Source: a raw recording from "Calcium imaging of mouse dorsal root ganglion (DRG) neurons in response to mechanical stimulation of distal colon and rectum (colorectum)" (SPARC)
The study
Colorectum, spinal nerves and T12 to S1 dorsal root ganglia (DRGs) are removed together and kept at 32–34°C. The authors stimulate the colorectum mechanically (distension, mucosal shear), then chemically, and record which DRG neurons respond and in which ganglia.

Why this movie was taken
It is one of many routine recordings, not chosen for its content. It shows the L2 DRG of a male, 18.1 weeks, zymosan group (treatment not explained in the record). VGLUT2 neurons express GCaMP6f (brighter when calcium rises). The stimulus, read from the file name, is probably graded distension, 15 to 60 mmHg; onset times are not recorded. Only a small share of a ganglion's neurons serve the colon. Widefield; 175 frames, one in 12 of 2100, over about 35 s (timing inferred from this mouse's other recordings), so brief events can be missed. Scale unknown. Top: fluorescence as deposited, reduced in size. Bottom: same field, aligned, each spot's rise over its baseline relative to its surroundings (black none, white 9%), lightly smoothed. It hides whole-field changes; movement, focus shifts or debris can light it up, and rings or crescents are probably dust.

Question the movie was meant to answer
Do any neurons in this ganglion change their calcium signal during colorectal stimulation, and if so which and when?

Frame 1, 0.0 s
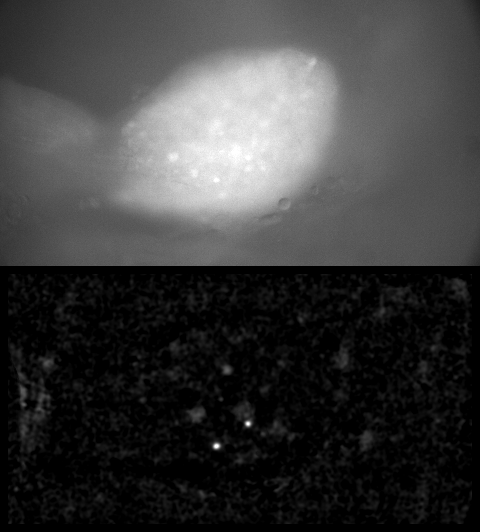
The L2 ganglion holds the cell bodies of pseudounipolar sensory neurons, each with one axon branch running to peripheral tissue and the other to the spinal cord. In mouse, colonic afferents of the lumbar splanchnic pathway have their somata mainly in the T10 to L1 ganglia [PMC6288476], and one tracing study of the colon found thoracolumbar cells no lower than L1 [PMC11263295]. L2 is therefore at or beyond the fringe, and most neurons here serve skin, muscle and other organs. Stretch of the colon wall opens mechanosensitive channels in the afferents' endings; spikes travel to the ganglion and can invade the soma, where voltage-gated channels admit calcium and GCaMP6f brightens. Graded distension tests which neurons respond, and at what pressure. Zymosan, often used to sensitise the colon, may have shifted these thresholds.

Most of the ganglion appears quiet. The scattered bright somata in the fluorescence reflect indicator level, resting calcium and depth, so brightness alone does not mark them as active. Two compact, soma-like spots in the lower central ganglion already sit well above their own baselines, and both coincide with bright spots in the fluorescence. They are probably neurons with raised calcium, through spontaneous firing or a stimulus already under way; one frame cannot separate these. A third, fainter spot higher up is uncertain, and the broad patches, including those outside the ganglion, probably reflect movement or focus.

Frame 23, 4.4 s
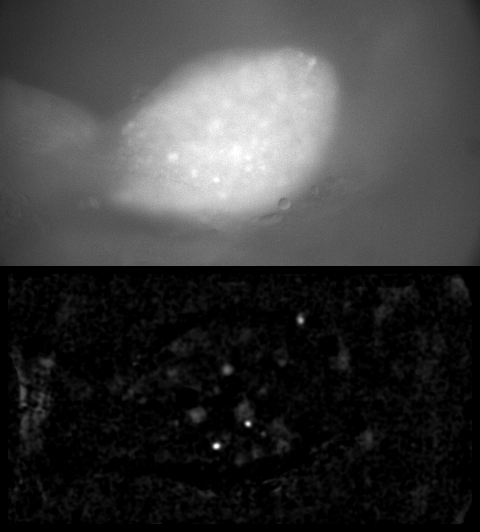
Two more neurons raise their calcium in this interval, with very different time courses. Beside the active pair in the lower central ganglion, a small soma that was only faintly raised at first brightens to a peak near 1.2 s and loses about half of that by 2.2 s. It holds or rises slightly again until about 3.2 s, then fades to roughly a quarter of its peak by 4.4 s. A fast rise, a fall and a shoulder fit a brief burst of spikes followed by a few more, with pumping and buffering removing the calcium as GCaMP6f releases it. In other work on mouse DRG somata, GCaMP6f usually returned to baseline within 1–2 s [PMC6513768], so the shoulder probably needs further spikes.

Near the ganglion's upper pole, a second soma emerges at about 1.4 s and climbs to a peak near 4.0 s, becoming visible in the fluorescence too. Its ramp probably reflects continuing spikes adding calcium faster than the cell clears it. A slowly adapting stretch afferent could do this, but without a known stimulus onset so could spontaneous firing. Its bright neighbour does not light up similarly, which argues against movement.

The original pair stay elevated, suggesting sustained firing or slow calcium clearance. The fainter third spot barely changes and remains uncertain.

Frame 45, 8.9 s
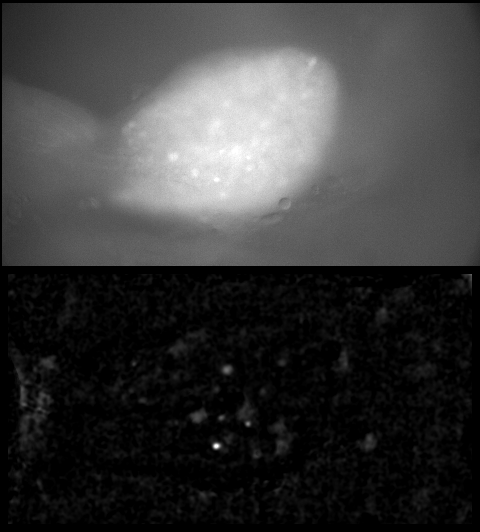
Two of the active neurons now recover, probably because their firing stopped or slowed. The soma near the upper pole, which peaked near 4.0 s, fades through 5.2 and 5.8 s and is close to baseline by 8.0 s. Once spikes no longer open somatic calcium channels, pumps and buffers clear the calcium while GCaMP6f releases it more slowly. Its rise and fall now look like a burst lasting a few seconds, so the slowly adapting reading is weaker unless the stretch itself ended.

The upper member of the original pair also dims, gradually from about 4.4 s, and has lost half of its rise by 8.9 s. A decline this slow is more likely firing that tapers off than one sudden stop. Its partner barely changes, so these neighbours are not sharing one time course; continued firing or slow clearance could hold it up. Between them and the third spot, a small soma glows weakly at 5.2 s and again at 8.0–8.9 s, perhaps from a few spikes. The third spot itself stays steady. These staggered changes show no common stimulus onset.

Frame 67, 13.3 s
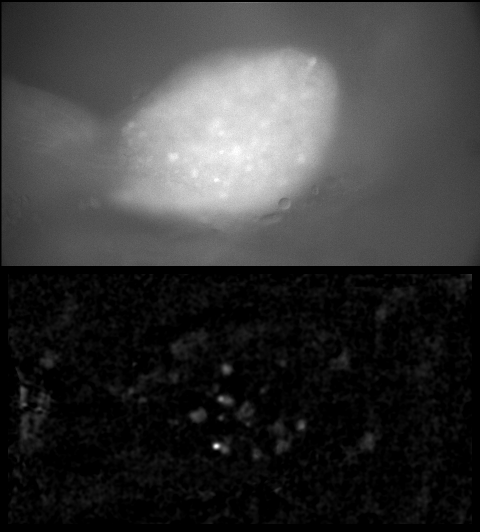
Several neurons raise their calcium in this interval, again at different times. The small soma between the original pair and the third spot keeps building and peaks near 11.8 s, then fades, so its earlier glimmers were probably repeated small bursts. Toward the ganglion's edge, on the side away from the tapered end, a soma that had been silent starts to rise between 10.4 and 10.7 s, strengthens by 11.9 s, dips at 12.5 s and is brighter again at 13.3 s. This stepped course suggests intermittent spikes, each group adding calcium before the last is cleared. Just below the steady third spot, another source is only weakly raised at 12.5 s and clearly raised by 13.3 s, as expected if a burst opened its calcium channels; its elongated shape could be two touching cells, and the smaller of them flickered briefly near 10 s. Both the edge soma and this source now stand out in the raw fluorescence, so a calcium rise is likelier than a shift in focus.

The upper member of the original pair fades to a small fraction of its early rise, as if its firing had nearly ended, while its partner stays high. A glow beside that partner strengthens and may be a neighbouring cell. Recruitment to rising pressure could produce such staggered onsets, but so could spontaneous firing.

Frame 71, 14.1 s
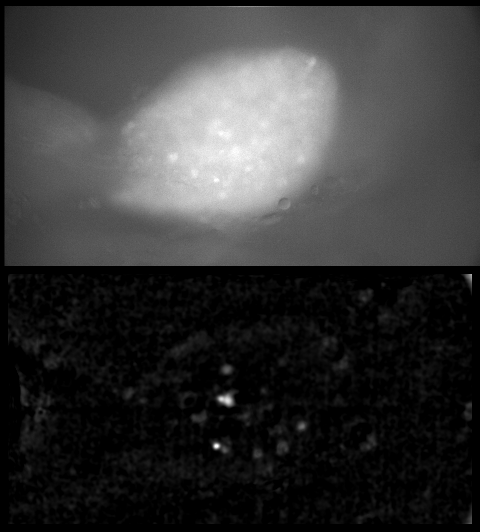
The elongated source below the steady third spot keeps gaining calcium, and it now looks like at least two touching neurons. At 13.3 s the smaller lobe, on the side toward the tapered end, was the brighter. The larger lobe beside it then climbs through each frame and matches it by 14.1 s, when two adjacent bright spots stand out in the fluorescence. Continued spiking probably brings calcium in faster than the cells clear it.

The two could share an input or fire independently, and light scattered from one may inflate the other. In other work, inflammation increased coupled activation of neighbouring mouse DRG neurons through gap junctions involving satellite glia, but nothing here tests that.

The third spot, the edge soma and the lower member of the original pair hold nearly steady. The preparation shifts slightly and the broad patches fade, but these steady neighbours argue against motion causing the doublet's rise. One local rise still does not mark a stimulus onset.

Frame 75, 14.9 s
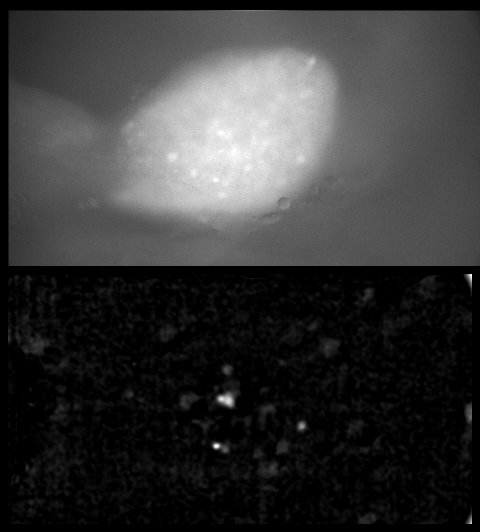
The doublet below the third spot is still loaded with calcium at 14.9 s, 1.6 s after it was clearly raised, but entry no longer outpaces removal. Both lobes climb to a shared peak near 14.5 s and have slipped by roughly a tenth at 14.9 s, and the two spots reach their greatest strength in the fluorescence at the same moment. Their neurons are therefore probably still firing, but more slowly than a second ago. The soma near the edge away from the tapered end gains by about a third and is clearer in the fluorescence too, consistent with another group of spikes on its earlier stepped course.

The third spot dims slightly, and the lower member of the original pair stays high beside its faint neighbour. The weak ring-to-patch glow toward the tapered end from the doublet is probably dust or movement as the preparation drifts. No new neuron clearly joins, so activity remains confined to a few cells, with no shared onset that would mark a pressure step.

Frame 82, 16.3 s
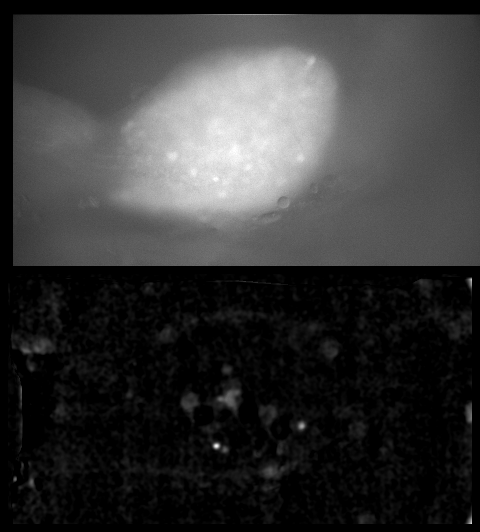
The doublet below the third spot now recovers, probably because its neurons stopped or slowed firing and pumps and buffers are clearing their calcium. Both lobes dim together from about 15.1 s and lose most of their rise by 16.3 s, and the two spots fade in the raw fluorescence too. Because these cells clear calcium within about a second, their earlier plateau was more likely maintained by continued spikes than by slow clearance. The near-parallel fall suits a shared burst, though light scattered from one cell could produce it.

The edge soma and the lower member of the original pair stay bright and compact while the preparation drifts, so lost focus is unlikely to explain the doublet's fall. Their persistence suggests continued firing, unless they clear calcium more slowly. The third spot weakens further. The broad residual glow around the doublet, and the patches and dark discs nearby, probably reflect movement or dust, and no new neuron clearly joins.

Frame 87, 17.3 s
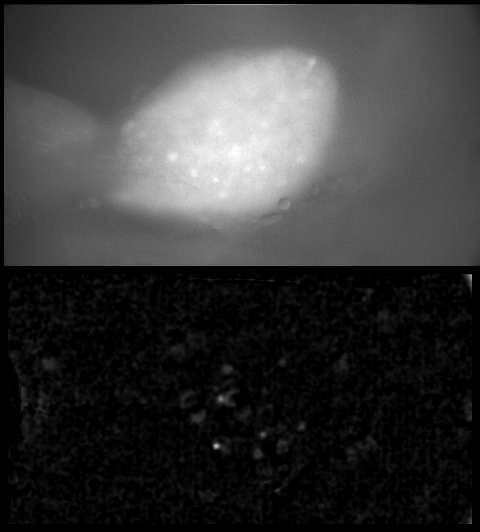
The soma near the edge is now recovering, probably because its intermittent firing slowed and calcium removal overtook entry. It is still bright at 16.5 s, dims from 16.7 s and is only faintly raised by 17.3 s, and it fades in the raw fluorescence too. Its fall begins before the ganglion moves, but the steepest part coincides with the tissue sliding back at 17.0–17.3 s, so a change of tilt or focus may exaggerate it.

The lower member of the original pair is still raised but has lost about a third of its signal since 14.9 s, and its faint neighbour weakens. Within the fading doublet, the smaller lobe shows as a compact spot again once the surrounding patch disappears with the shift. The small soma between the edge cell and the original pair reappears at 17.3 s. It is the same neuron that fired a burst in the first seconds of the recording, silent since about 6 s, so this is probably a second burst, though sharper focus could contribute.

The return movement is itself informative. Two other distension recordings of this ganglion slide back within about half a second of the same time, while a shear recording shows no such slide, so it probably marks a fall in colonic pressure. The edge soma quietens with it and the small soma starts with it, so the neurons do not share one response.

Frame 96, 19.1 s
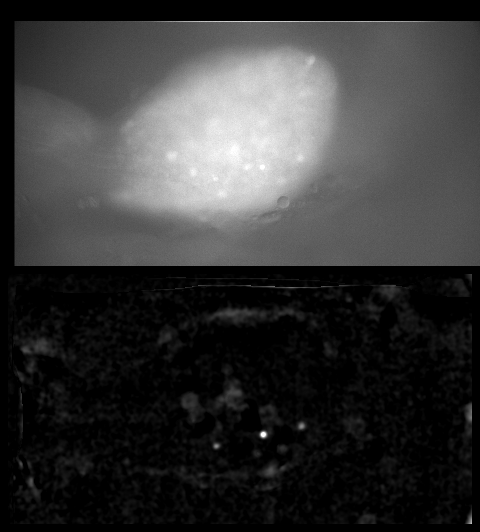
The small soma between the edge cell and the original pair is now clearly active, probably because a burst of spikes opened its calcium channels. It is weak at 17.3 s, strong by 17.7 s, and still high at 19.1 s. It also brightens in the raw fluorescence and stays up while the ganglion is nearly still until 18.5 s, so new calcium is now a better explanation than sharper focus. Its burst near 1.2 s lost half its signal in about a second, so a signal held for well over a second suggests continued spiking.

The edge soma is faint until 18.5 s, then rises again by 19.1 s and stands out in the fluorescence as other somata soften. This fits another group of intermittent spikes, but it begins in the same few tenths of a second as a large shift of the ganglion. The new stretch may have driven it, or the shift may have brought it into better focus.

The lower member of the original pair keeps losing calcium, including a fifth of its remaining signal between 17.3 and 18.5 s while the ganglion is still, so this is a real decline rather than blur. The doublet's smaller lobe fades too. The shift probably produces the arc along the ganglion's margin. Whether distension moved the tissue is not recorded.

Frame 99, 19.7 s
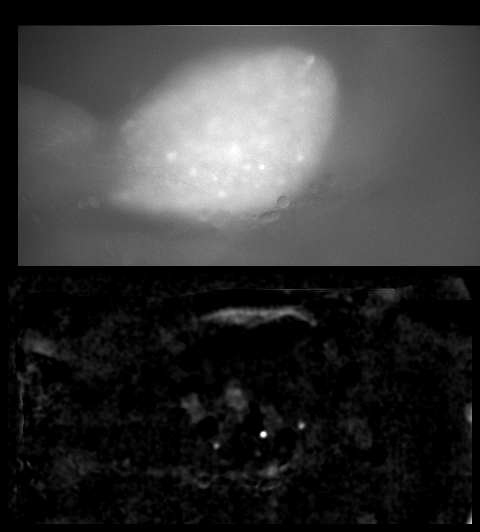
The small soma between the edge cell and the original pair is still loaded with calcium about 2 s after it became strong at 17.7 s. It is therefore probably still firing, because its own first burst, near 1.2 s, halved within about a second. It stays compact and near the top of the display range, so a modest further rise or fall could be hidden.

The edge soma keeps the rise it regained by 19.1 s with only a slight gain, and the lower member of the original pair fades a little further, continuing its slow decline. No new neuron joins.

The main change is mechanical: the arc along the ganglion's upper margin strengthens steadily from 19.1 to 19.7 s as the preparation shifts. It follows the tissue border rather than any soma, so it is probably the ganglion sliding or tilting. Two other distension recordings of this ganglion begin a similar slide within about half a second of this one, and a shear recording shows none. Distension pulling through the attached nerves is therefore a likelier cause than bath flow or relaxation, and a pressure step probably began near 18.8 s. Of the clearly active cells, only the edge soma rose with it.

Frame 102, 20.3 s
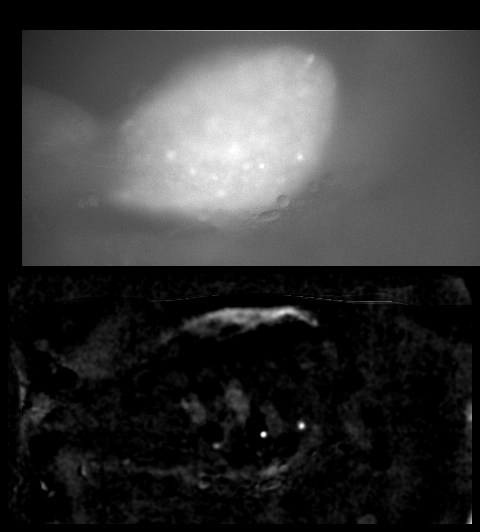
The soma near the edge is gaining calcium again, probably because another group of spikes has opened its channels before the last load was cleared. It climbs through each frame from 19.7 to 20.3 s and also brightens in the raw fluorescence. Reference somata elsewhere keep nearly the same contrast over these frames, so sharper focus across the field cannot explain the gain. A tilt that favours the ganglion's margin could still add to it, because the cell gains while the tissue slides. After its steps at 11–13 s, its fall by 17.3 s and its return by 19.1 s, repeated bursts remain the best reading, whether driven by stretch or spontaneous.

The small soma beside it stays near the display limit, now about 2.6 s after becoming strong, which again favours continued firing. The lower member of the original pair weakens and smears slightly, which may be blur as much as falling calcium.

The ganglion keeps shifting: the marginal arc widens and strengthens, and patches outside the ganglion change with it, supporting movement. No new neuron joins, so only this one cell's rise stands out.

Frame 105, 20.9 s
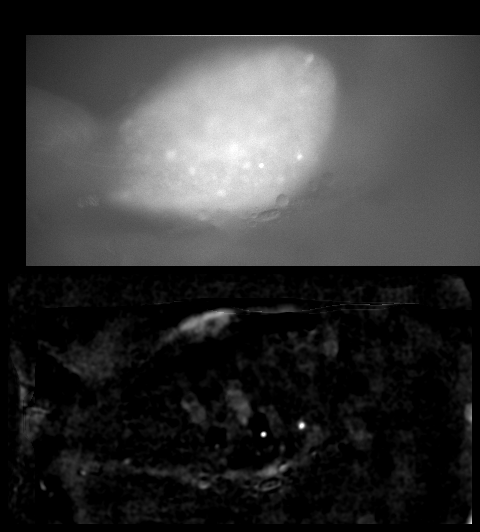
The lower member of the original pair has finally cleared its calcium, probably because its firing stopped and pumps and buffers caught up. Its weak remaining signal sags at 20.5 s, drops through 20.7 s and is almost gone at 20.9 s, and its spot disappears from the raw fluorescence while nearby somata stay visible. That favours falling calcium over the blur suggested at 20.3 s. This drop ends a slow decline: the cell was raised from the start of the recording, began to fade near 15 s and took about six seconds to reach baseline. A neuron whose firing tapers off explains that course, but slow clearance in this particular cell is not excluded. Because it was active throughout the early recording and fades while the tissue is being pulled, a held stretch is a poor explanation for its plateau and spontaneous firing a better one.

The edge soma keeps its regained calcium, and the small soma beside it stays bright more than 3 s after becoming strong, so the quieting is not shared. The marginal arc abruptly loses the half away from the tapered end, probably because the shifting field border reaches it. No new neuron clearly joins.

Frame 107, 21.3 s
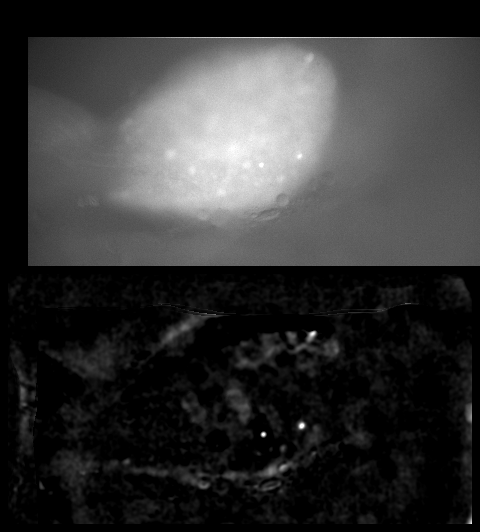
The two active neurons stay loaded with calcium, and no other cell convincingly joins them. The edge soma keeps the rise it regained by 19.1 s, while the small soma beside it remains compact and bright about 3.6 s after becoming strong. Both are probably still spiking. GCaMP6f in mouse DRG somata usually returns to baseline within 1–2 s [PMC6513768], and the small soma itself lost half of its first burst in about a second. Slow clearance in the edge soma is less firmly excluded.

Near the upper pole, a spot brightens at 21.1 s and again at 21.3 s over an already bright soma or pair of somata. A burst of spikes could do this, but the raw fluorescence there softens rather than brightens, and a patchwork rises around the spot at the same time. The field border is also moving closer and changes the surroundings used for comparison, so displacement is the likelier explanation. The marginal arc keeps shrinking as that border advances, which also gives no sign of a stimulus onset.

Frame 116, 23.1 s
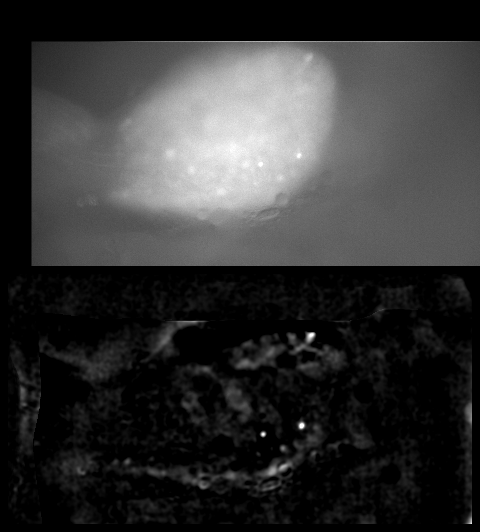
The same two neurons stay loaded with calcium, and no other cell clearly joins them. The small soma between the edge cell and the former active pair has now been strong for about 5.4 s, and the edge soma has held its latest rise for about 4 s. Both remain compact spots in the raw fluorescence. Since the small soma's first burst halved in about a second, its plateau favours continued spiking; the same is likely, though less certain, for the edge soma. A held stretch could drive it, but so could spontaneous firing.

A faint soma near the lower margin, below these two, strengthens by about 22 s and then holds. A few spikes could explain this, but the neighbouring margin brightens too, and the change follows the growing displacement, so movement is as likely.

The upper-pole spot persists inside a branching patchwork that expands by 21.7 s and then barely changes. Its spread across many cells and the tissue between them, as the ganglion shifts, supports displacement over firing.

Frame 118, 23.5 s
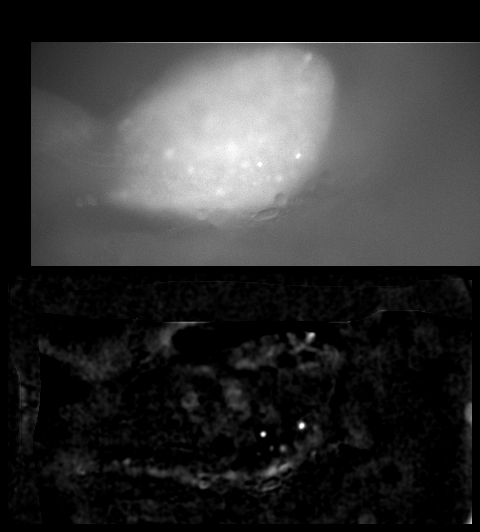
The two active neurons stay loaded with calcium while the weaker signals around them fade, so activity in this ganglion is still confined to those two somata. The edge soma and the small soma beside it remain compact and bright at 23.5 s, the smaller one nearly 6 s after becoming strong, which continues to favour ongoing spiking over slow clearance.

The upper-pole spot dims together with its branching patchwork, the central patches and the glow along the lower margin as the ganglion shifts slightly. A shared fade across cells and the tissue between them fits movement or focus better than many neurons clearing calcium at once, and it strengthens the displacement reading of that spot. The faint soma near the lower margin dims only a little, and a smaller dot beside it strengthens slightly. A few spikes could do this, but it is too weak and too close to the movement to count as recruitment.

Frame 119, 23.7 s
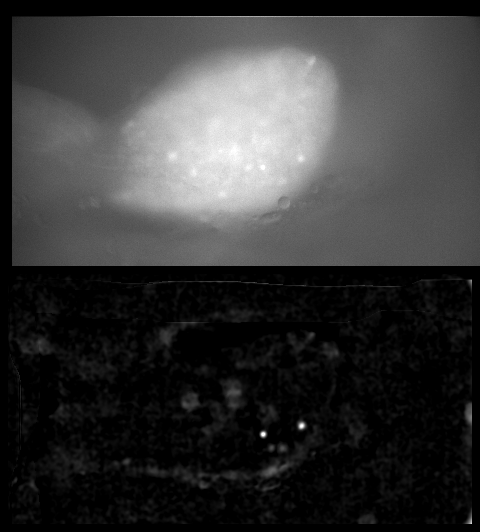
The ganglion moves abruptly here while the calcium signal stays in the same two neurons. Within 0.2 s the field border jumps and many somata look crisper, so the tissue has moved and its focus has probably changed. The upper-pole spot almost disappears along with its branching patchwork, which supports displacement rather than a burst: a loaded neuron would not be expected to lose its rise so quickly and in step with the surrounding tissue.

The small soma and the edge soma both stay raised through this jump, so their signals do not depend on one position or focus. The edge soma does lose about a quarter of its raw contrast in this single step, too fast for calcium removal, so part of its gain during the shift was probably better focus at the ganglion's margin. Beside the faint soma near the lower margin, the smaller dot is now nearly as bright, and both outlast the fading margin glow. Weak firing is possible, but neither stands out in the raw fluorescence.

Two other distension recordings of this ganglion jump back within about half a second of this time and a shear recording does not, so release of colonic pressure is the likeliest cause. Neither active neuron falls silent at the release.

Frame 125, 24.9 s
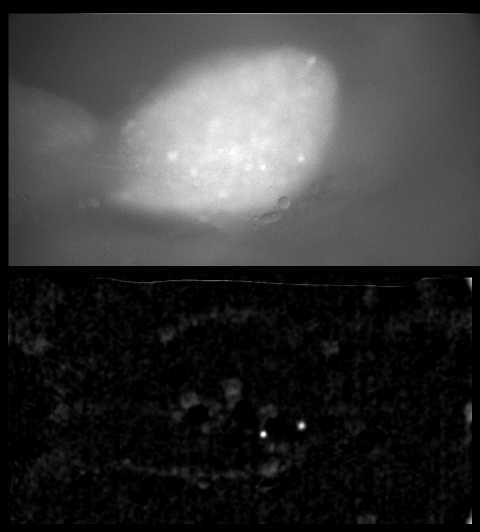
The same two neurons keep their calcium, now through a calmer stretch after the jump. The small soma is still compact and near the display limit about 7 s after becoming strong, and the edge soma holds most of the rise it regained by 19.1 s. Both are probably still spiking: the small soma halved its first-second burst in about a second, and both plateaus continue after the tissue has stopped moving. If the jump marked a release of stretch, their firing outlasts it.

The paired dots near the lower margin part company. The one farther from the small soma fades at once after the jump and is weak by 24.3 s, as the margin glow shrinks, so movement explains it well. Its neighbour peaks at 23.9 s, sags by about a third and is still faintly raised at 24.9 s, so weak firing remains possible for that cell alone. The last of the upper-pole patchwork is gone by 23.9 s and does not return, again favouring displacement. No new neuron joins, and the jump is not followed within about a second by any wider response.

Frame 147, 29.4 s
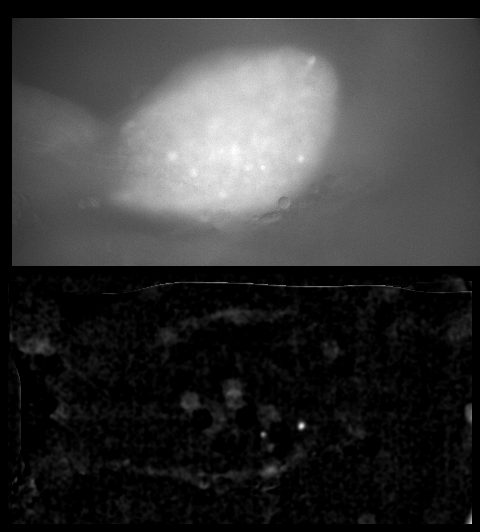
The small soma beside the edge cell is now recovering, probably because its firing slowed or stopped and pumps and buffers overtook calcium entry. It stays bright until about 27.2 s, shrinks by 28.0 s and has lost more than half its rise at 29.4 s, and its spot dims in the raw fluorescence too. The edge soma stays compact and bright throughout, so a general focus loss is unlikely. Losing that much in about 2 s after nearly 10 s of elevation, the small soma fits sustained spiking better than slow clearance. The edge soma, now raised for about 10 s, is probably still firing.

Another neuron, toward the former active pair, fires a short burst: it appears at 26.1–26.6 s, holds until about 28.2 s and is gone within about a second, with a matching spot in the raw fluorescence and little change around it. Of the paired dots near the lower margin, the one closest to the small soma also strengthens alone, peaking near 28.0 s, then fades. With its partner fading and the margin glow little changed, weak firing is more plausible than at 24.9 s. These staggered events still mark no shared stimulus onset or offset.

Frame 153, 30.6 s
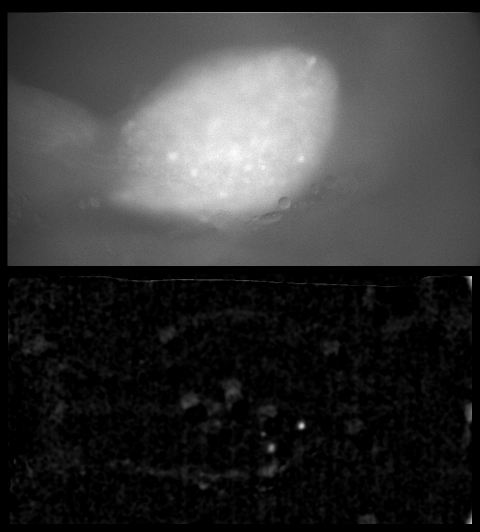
A neuron near the lower margin, just below the small soma, is gaining calcium, probably because new spikes are opening its channels. It is faint until 29.8 s, then climbs through 30.0 and 30.2 s to a compact, clearly raised spot that holds at 30.6 s. It is probably the dot that peaked weakly near 28.0 s, so this would be a second, stronger burst. The margin glow beside it weakens as the ganglion shifts, and the edge soma stays compact, so movement is a poorer explanation than before, although the cell barely stands out in the raw fluorescence.

The small soma meanwhile keeps recovering, losing nearly half of what remained but still faintly raised at 30.6 s, with its spot in the fluorescence shrinking too. The edge soma remains bright, more than 11 s after regaining its rise, but begins to slip from about 30 s. The ganglion slides back a little at 30.0–30.4 s, as it does within about half a second of this time in two other distension recordings, so a last pressure step may have ended here. The edge soma's decline starts with it, while the lower-margin neuron rises, so three close neighbours still follow separate courses.

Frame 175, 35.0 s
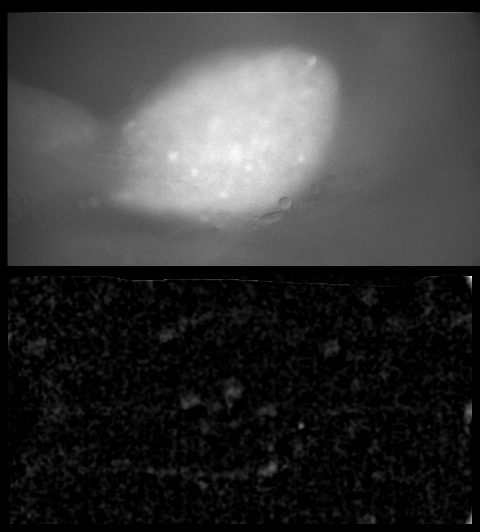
The last two active neurons now clear their calcium, probably because their firing slows. The edge soma, already slipping since about 30 s, falls steadily through 32.0 and 32.8 s and at 35.0 s keeps a little under half of its former rise. Its spot also dims in the raw fluorescence while other bright somata stay sharp and the ganglion hardly moves, so lost focus is unlikely. A slide this gradual, over about 5 s, fits firing that tapers off better than one sudden stop, though slow clearance after more than 10 s of loading could contribute. The neuron near the lower margin sags by 32.0 s, recovers a little at 32.8 s, perhaps from a few more spikes, and is only weakly raised by 35.0 s. The final frame is grainier, so the size of that last drop is uncertain.

The patches that outlast both cells are broad and nearly fixed, consistent with displacement. Across the recording, eight somata rose convincingly and at least two more did so weakly or briefly, at staggered times. The small soma that fired in the first seconds and the one strong from 17.7 s are one neuron, so it counts once. This ganglion was therefore sparsely active, and without recorded stimulus times the movie cannot firmly separate responses to distension from spontaneous firing.

